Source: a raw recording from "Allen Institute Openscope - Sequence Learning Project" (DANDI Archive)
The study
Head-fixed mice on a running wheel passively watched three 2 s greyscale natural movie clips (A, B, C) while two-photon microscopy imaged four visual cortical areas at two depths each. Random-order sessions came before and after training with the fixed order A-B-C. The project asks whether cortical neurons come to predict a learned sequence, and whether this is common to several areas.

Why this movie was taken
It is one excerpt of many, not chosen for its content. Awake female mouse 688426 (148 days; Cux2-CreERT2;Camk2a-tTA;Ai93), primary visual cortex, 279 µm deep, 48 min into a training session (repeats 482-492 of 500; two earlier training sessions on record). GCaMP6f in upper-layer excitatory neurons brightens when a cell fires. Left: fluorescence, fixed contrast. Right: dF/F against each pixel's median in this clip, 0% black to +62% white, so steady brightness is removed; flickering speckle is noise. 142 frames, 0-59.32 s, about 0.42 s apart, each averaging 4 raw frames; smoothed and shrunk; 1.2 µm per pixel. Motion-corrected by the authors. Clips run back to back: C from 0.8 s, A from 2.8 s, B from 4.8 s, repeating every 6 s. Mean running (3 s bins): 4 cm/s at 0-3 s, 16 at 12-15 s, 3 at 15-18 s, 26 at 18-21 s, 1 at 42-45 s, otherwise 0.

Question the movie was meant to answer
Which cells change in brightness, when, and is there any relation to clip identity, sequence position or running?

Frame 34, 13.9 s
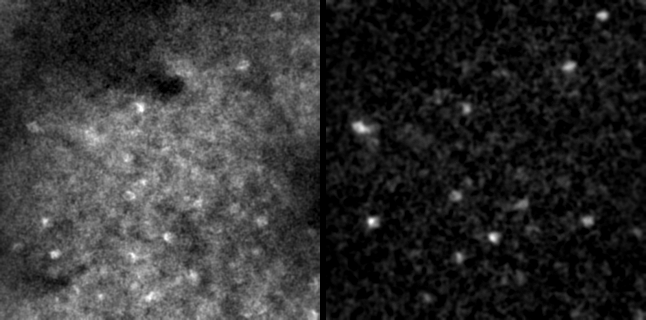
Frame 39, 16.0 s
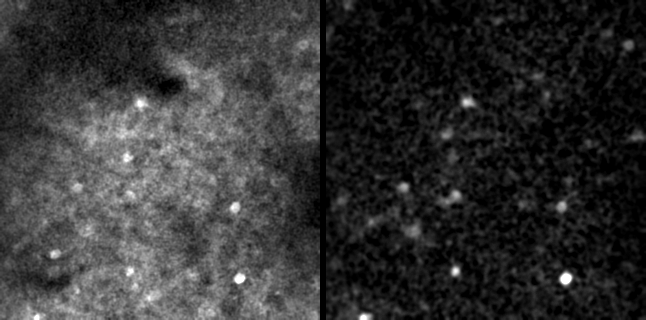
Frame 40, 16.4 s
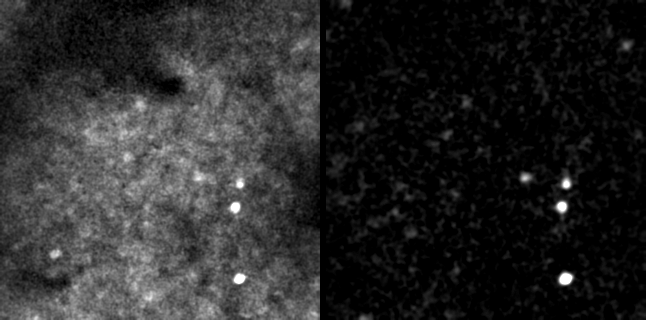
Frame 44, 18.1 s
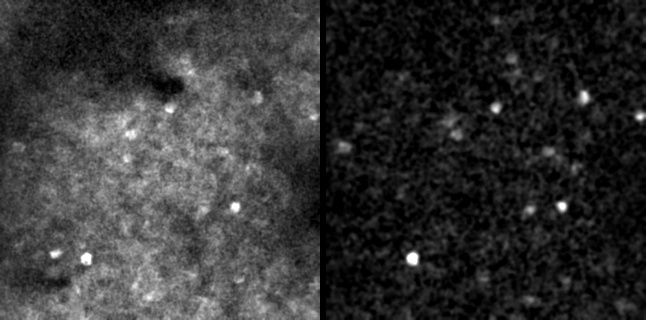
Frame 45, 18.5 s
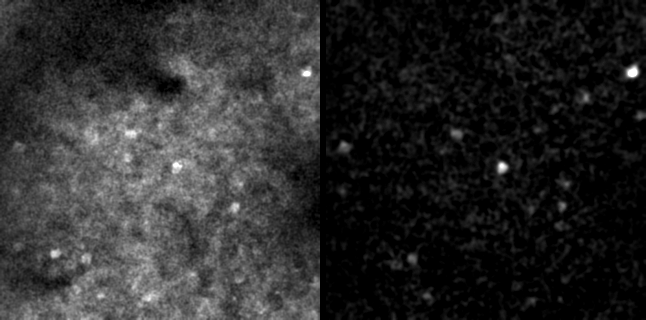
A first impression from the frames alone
Mid-B membership partly repeats: small subsets of cells recur, often every second pass. Seen: three somata raised at 18.1 s are raised together again at 30.3 s, 1.3 and 1.5 s into B: the one beside the steady cell, the right-sided B candidate, and a weaker soma just to the latter's left. A different pair, the right-sided candidate and an upper soma right of the vessel, is shared by 18.1 and 24.0 s. A weak right-of-centre soma is raised at both 11.8 and 53.9 s, 1.0-1.1 s into B. This qualifies my summary, which called the response stable in timing but not in membership. Inference: B may recruit from a limited pool of unreliable cells, with partly overlapping subgroups on different passes, rather than arbitrary near-threshold cells.

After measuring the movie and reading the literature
Mid-clip cells recur, barely beyond chance
About one second into one film clip more mouse visual cortex cells fire and a few fire again on later showings, but once the larger number of active cells is allowed for, the overlap is only borderline, so a special recurring pool is not established.

Against the finding first: its own refuter, overlap no greater than for equal numbers of active cells, is close to met. Weighting cells by activity, 45 shared cells are expected at mid-B and 37 are seen (p=0.84). That null ignores bursts; a fairer one, keeping each cell's activity within each pass and the number active in each window, expects 27.5 (p=0.05), and without the four named cells expects 20 against 21 seen (p=0.42). My earlier p=0.003 used a null that let the number of active cells fall.

What is seen is real as brightness. The soma beside the steady cell, the right-hand lower soma and its weaker neighbour rise together at 18.1 and 30.3 s; the right-hand soma and one by the vessel are shared by 18.1 and 24.0 s. Drift and repeated frames are excluded. Of 261 cells, 74 are active at mid-B at least once in nine passes, 19 twice or more, none five times.

The added structure fails. Sharing is greatest between consecutive passes, not alternate ones. Co-membership is not clearly above chance (p=0.27 and 0.09). The 11.8/53.9 s cell is not tied to B, and the right-hand soma often begins in A.

The same plane in random order, two days earlier, gives mixed evidence. The mid-B pattern is stronger in B than in A (p=0.0017) or C (p=0.0009), on 5 of 7 B showings against 3 of 22 others, and misaligned controls fail. But B does not clearly exceed grey (p=0.06), the soma beside the steady cell fires on 4 of 9 grey and 1 of 7 B showings, and the 19 readable pool cells respond almost equally to B, A and grey. None of three other ordered movies repeats it.

I conclude, as inference, that more cells fire at this moment of B, with at most a weak bias towards the same ones, in this one mouse and plane. Cause is untested: visual features, gain and arousal are not separable here. Sparse, timed but stochastic responses to natural movies in mouse V1 are already published (PMC8397750); nothing firm is left as new. The record reports no such analysis and no project paper was found.

A loose end: the right-hand soma answers 4 of 6 A and 0 of 23 other showings in random order, yet fires through B on 4 of 9 ordered passes. It is one cell, chosen afterwards, and worth only a check in the full recording.

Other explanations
1. A limited pool specific to mid-B, reused unreliably (first reader): borderline overlap (p=0.05; 0.42 without named cells) and template transfer for it; pool-wide event rates and grey responses against. About 20%.
2. Purely arbitrary active cells with no bias to B: the equal-number test allows it (p=0.84), the B v A and B v C transfer speaks against. Included within the best explanation's weak end.
3. Alternating subgroups or ensembles: no lag-2 excess, co-membership not significant, low power with 9 passes. About 5%.
4. Pool learned from the A-B-C order: needs untrained random-order sessions; the random movie followed one earlier training session and 500 repeats. Untested; about 3%.
5. Arousal or running: could drive the drift and the 18.1 s peak near a 26 cm/s bout; pupil and eye position unavailable, running not regressed out. Not excluded as a contributor.
6. Imaging artefact: drift, duplicates checked; about 2%.

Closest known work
Nearest: PMC8397750 (opened; Xia et al. 2021): mouse V1 L2/3 responses to repeated natural movies are sparse, precisely timed but stochastic episodes, unstable in gain. Same: area, layer, brief variable responses. Differs: 30 repeats of one movie, no fixed versus random clip order. Left as new: nothing firm; only the weak transfer of a mid-clip pattern between ordered and random sessions.
PMC7018721 (opened): small sets of V1 cells for each natural image, partly overlapping cells active on different trials; static images.
PMC8397766 (opened): natural-movie responses drift over weeks.
PMC8376248 (opened): stable and flexible ensemble members over weeks; ensembles not demonstrated here.
PMC10849505 (opened): multi-day ABCD grating sequences in V1 L2/3, sparser responses after training and slow within-session drift; no overlap test of this kind.

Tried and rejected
Rotation null as main evidence: rejected, it does not hold counts. All-phase population correlation: not above null (p=0.27); only 0.8-1.6 s reaches p<=0.02, by the same rotation null. ROI-free pixel template: p=0.012 aligned but 0.029 misaligned; its day-1 result (p=0.005) also dropped because registration there is r 0.59. Random-order movie's own B overlap with re-detected cells: p=0.18 at 1.0 s, 0.025 at 1.4 s, while grey at 1.4 s gives 0.02. Circular shift of the projection: 0 of 135 shifts reach the observed B difference, for a stimulus link, but pools grey with A and C.
Could processing produce it? Four-frame averaging (0.42 s) blurs timing, the display caps (235,206) near 58%, and spots were picked from this clip's maximum; these act on all phases alike. Excerpting matters more: 9 full passes, and the phase was chosen by the reader from them.

